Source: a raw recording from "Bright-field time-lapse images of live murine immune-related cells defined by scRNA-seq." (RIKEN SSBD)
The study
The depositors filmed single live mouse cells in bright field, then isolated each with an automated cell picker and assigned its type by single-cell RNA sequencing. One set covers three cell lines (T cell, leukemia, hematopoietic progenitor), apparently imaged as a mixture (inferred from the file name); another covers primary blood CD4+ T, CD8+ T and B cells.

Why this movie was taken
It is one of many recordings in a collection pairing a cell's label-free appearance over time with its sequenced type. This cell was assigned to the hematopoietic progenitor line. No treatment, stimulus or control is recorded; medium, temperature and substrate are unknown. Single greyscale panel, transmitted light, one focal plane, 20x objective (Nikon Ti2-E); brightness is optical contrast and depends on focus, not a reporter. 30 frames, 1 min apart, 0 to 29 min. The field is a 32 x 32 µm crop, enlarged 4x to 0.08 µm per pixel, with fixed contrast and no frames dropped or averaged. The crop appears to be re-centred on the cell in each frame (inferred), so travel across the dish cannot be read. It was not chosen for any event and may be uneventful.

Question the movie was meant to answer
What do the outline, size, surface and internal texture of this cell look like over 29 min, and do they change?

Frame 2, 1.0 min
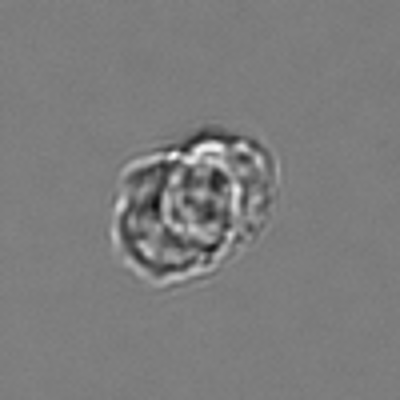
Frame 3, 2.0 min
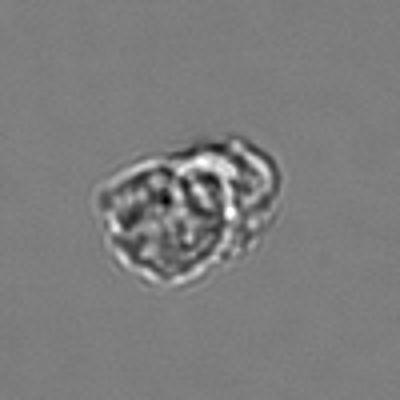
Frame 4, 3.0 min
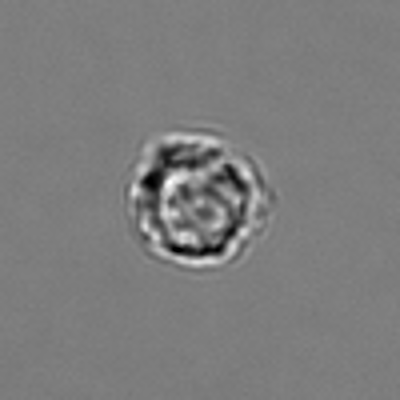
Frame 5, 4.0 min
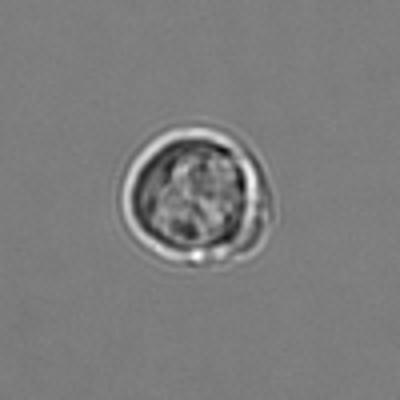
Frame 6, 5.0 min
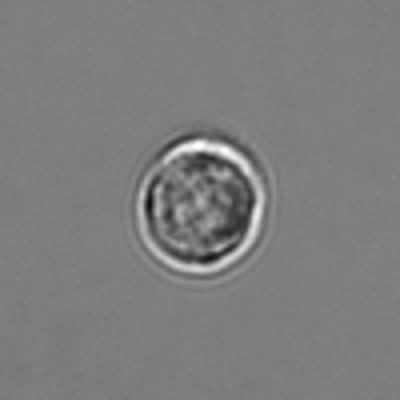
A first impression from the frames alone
Inner arcs and the lobe edge may outline one second rounded body of about 9 µm, overlapping the main body. Seen: an inner curved boundary accompanies a bulge at 1, 9, 10 and 11 min and a crease at 13 min. At 10-13 min the visible notch often marks where the inner line or dark wedge reaches the margin. By eye, the distance from the inner arc or crease across to the bulge's outer edge is roughly 9 µm at 1, 9, 11 and 13 min and somewhat more at 10 min, although the visible lobe height varies from under 1 to 4 µm. Inference: the arc and lobe edge may be opposite sides of one large, partly overlapping lobe that tips into and out of view. This would explain lobes lost within one minute (2 to 3 and 14 to 15 min) and would make the 13 min crease a lobe boundary rather than a contractile fold. The notes treat these arcs mostly as separate nuclear, fold or diffraction candidates. A second attached cell or cell fragment is less likely but not excluded, because the culture was probably mixed.

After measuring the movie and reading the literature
Cell's side lobe: second round body not shown
In one mouse blood-progenitor cell, a pale side lobe is accompanied in 4 of 8 lobed frames by a clear curved line inside the cell on the opposite side, but only one frame fits a single round outline of about 9 micrometres and an automatic measurement does not confirm a fixed size, so a second round body is not shown.

The decisive tests, a z-stack with membrane and nuclear dyes and an RNA doublet check, cannot be run on this record, and one test that could be run came out against the proposal. With body and lobe located automatically, the distance from inner arc to lobe edge is not constant over 11 lobed frames (SD 1.14 µm, P=0.15).

What is seen: one cell typed as a blood progenitor alternates between a smooth round shape and one with a pale lobe at its upper right. The proposal is that the lobe edge and a curved line inside the cell outline one round body about 9 µm wide.

Circles fitted to the lobe edge from hand-picked points are 8.7-9.4 µm wide in 5 of 8 frames (9-13 min) and 7.5-8.5 µm in three. Extended through the cell, that circle falls on the inner arc in 1 of 6 frames, at 11 min, well above 240 control placements. Arcs opposite the lobe exceed every lobe-free score in 4 of 8 frames; three of eight are not significant. With hand picks the separation looked steady (8.8 µm, SD 0.3, five frames chosen after scoring), but the hand-free result removes confidence in that. The arcs are also more curved than the lobe edge, and strong arcs occur without a clear lobe.

Size argues against a bulky round body. A lobe displaced enough to show its far edge should leave a cell 11.3-11.7 µm wide when absorbed; two methods give 9.9 and about 10.5 µm afterwards. The later single rounded outline makes a second cell unlikely.

What is untested is the cause. A flattened protrusion overlapping the body in projection (about 35%), a bleb with neck or folds (30%) and a nuclear edge (20%) remain open. Lobe-edge contrast is reversed in 8 of 8 frames, but lobe texture is low in only 3 of 7. One wide-field plane superimposes everything above and below it, so projection, defocus rings and 4x enlargement of 0.32 µm pixels could create or join such lines; duplicated frames were not found.

The pairing repeats in none of five other movies: arcs point opposite lobes at about the chance rate. Lobes themselves appear in two of three other progenitor movies.

The record does not mention it and no paper was found. The nearest work opened describes pseudopod sheets under 0.75 µm thick that projections hide; quick blebs are known in T cells. The claim is limited to this one cell.

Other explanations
1. Bleb or hernia-like lobe beside the body, with the lines inside being neck, folds or cortex: about 30%. For: necked lobes in another progenitor cell; quick loss; tighter inner arcs; constant separation fails hand-free. Against: a coplanar 9 µm cap would add 122-219 µm3, more than either size estimate, though with the hand-free estimate the margin is small; it does not predict f12.
2. Nuclear boundary: about 20%. For: arc diameter 5.8-7.7 µm and an arc at 3 min without a clear lobe. Against: a fixed round 6.5 µm nucleus behind the arc would cross the rim in f2, f3 and f14 by 0.9, 2.4 and 1.4 µm. A deformable nucleus is not excluded.
3. Diffraction, defocus or chance texture: about 10% overall; likely for f11, f13, f15, unlikely for f12.
4. Second attached cell or fragment: about 5%. Against: f19-27 show one rounded outline (area 92-97 µm2, solidity 0.985-0.990), so a partner would have to stay almost exactly hidden or leave unseen. RNA doublet test not available.

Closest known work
Nearest: PMC5614560 (passages read): free-standing pseudopod sheets <0.75 µm thick in HL-60 cells, not easily identified in 2D projections; similar protrusions in Jurkat T cells. Same: blood-derived cells, thin protrusions that a projection can hide. Differs: human, labelled 3D light-sheet; no label or z-stack here.
PMC7028084 (passages read): mouse T-cell blebs after Arp3 knockdown, about 3 µm, about 2% of cell area, expanding in 19 s and retracting in 32 s. Same: loss within a minute is ordinary. Differs: perturbed cells, smaller, several per cell.
PMC4328143 (passages read): contractility-driven blebs in zebrafish progenitors. Differs: fish embryo, stable bleb.
PMC4749172 (passages read): spontaneously blebbing rat WC256 cells. Differs: carcinosarcoma.
PMC8253594 (search abstract only): single large necked leader bleb in confined melanoma.
Left as new: only the arc-and-lobe pairing in one progenitor cell, which did not repeat in the other movies.

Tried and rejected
Constant span: hand-picked P=0.0017 (n=8) and 0.017 (n=5, chosen after scoring), hand-free P=0.15 (n=11); treated as unconfirmed. Closed single circle: 1 of 6. A bulky round second body of the cell's own cytoplasm: disfavoured by size. Fixed round 6.5 µm nucleus. First free search without an interior limit picked rim shading and had a null maximum of 92, so it was restricted. The hand-free method has its own weakness: mask direction is unreliable when the lobe is small or the outline rough, and it misses the f14 arc. Errors in body centre would inflate the negative apex-to-edge correlation. Rim diameter depends on focus and drifts (9.61 to 9.94 µm between two lobe-free spells). Needed but impossible here: z-stack, membrane and nuclear dyes, sub-minute frames, RNA doublet check.

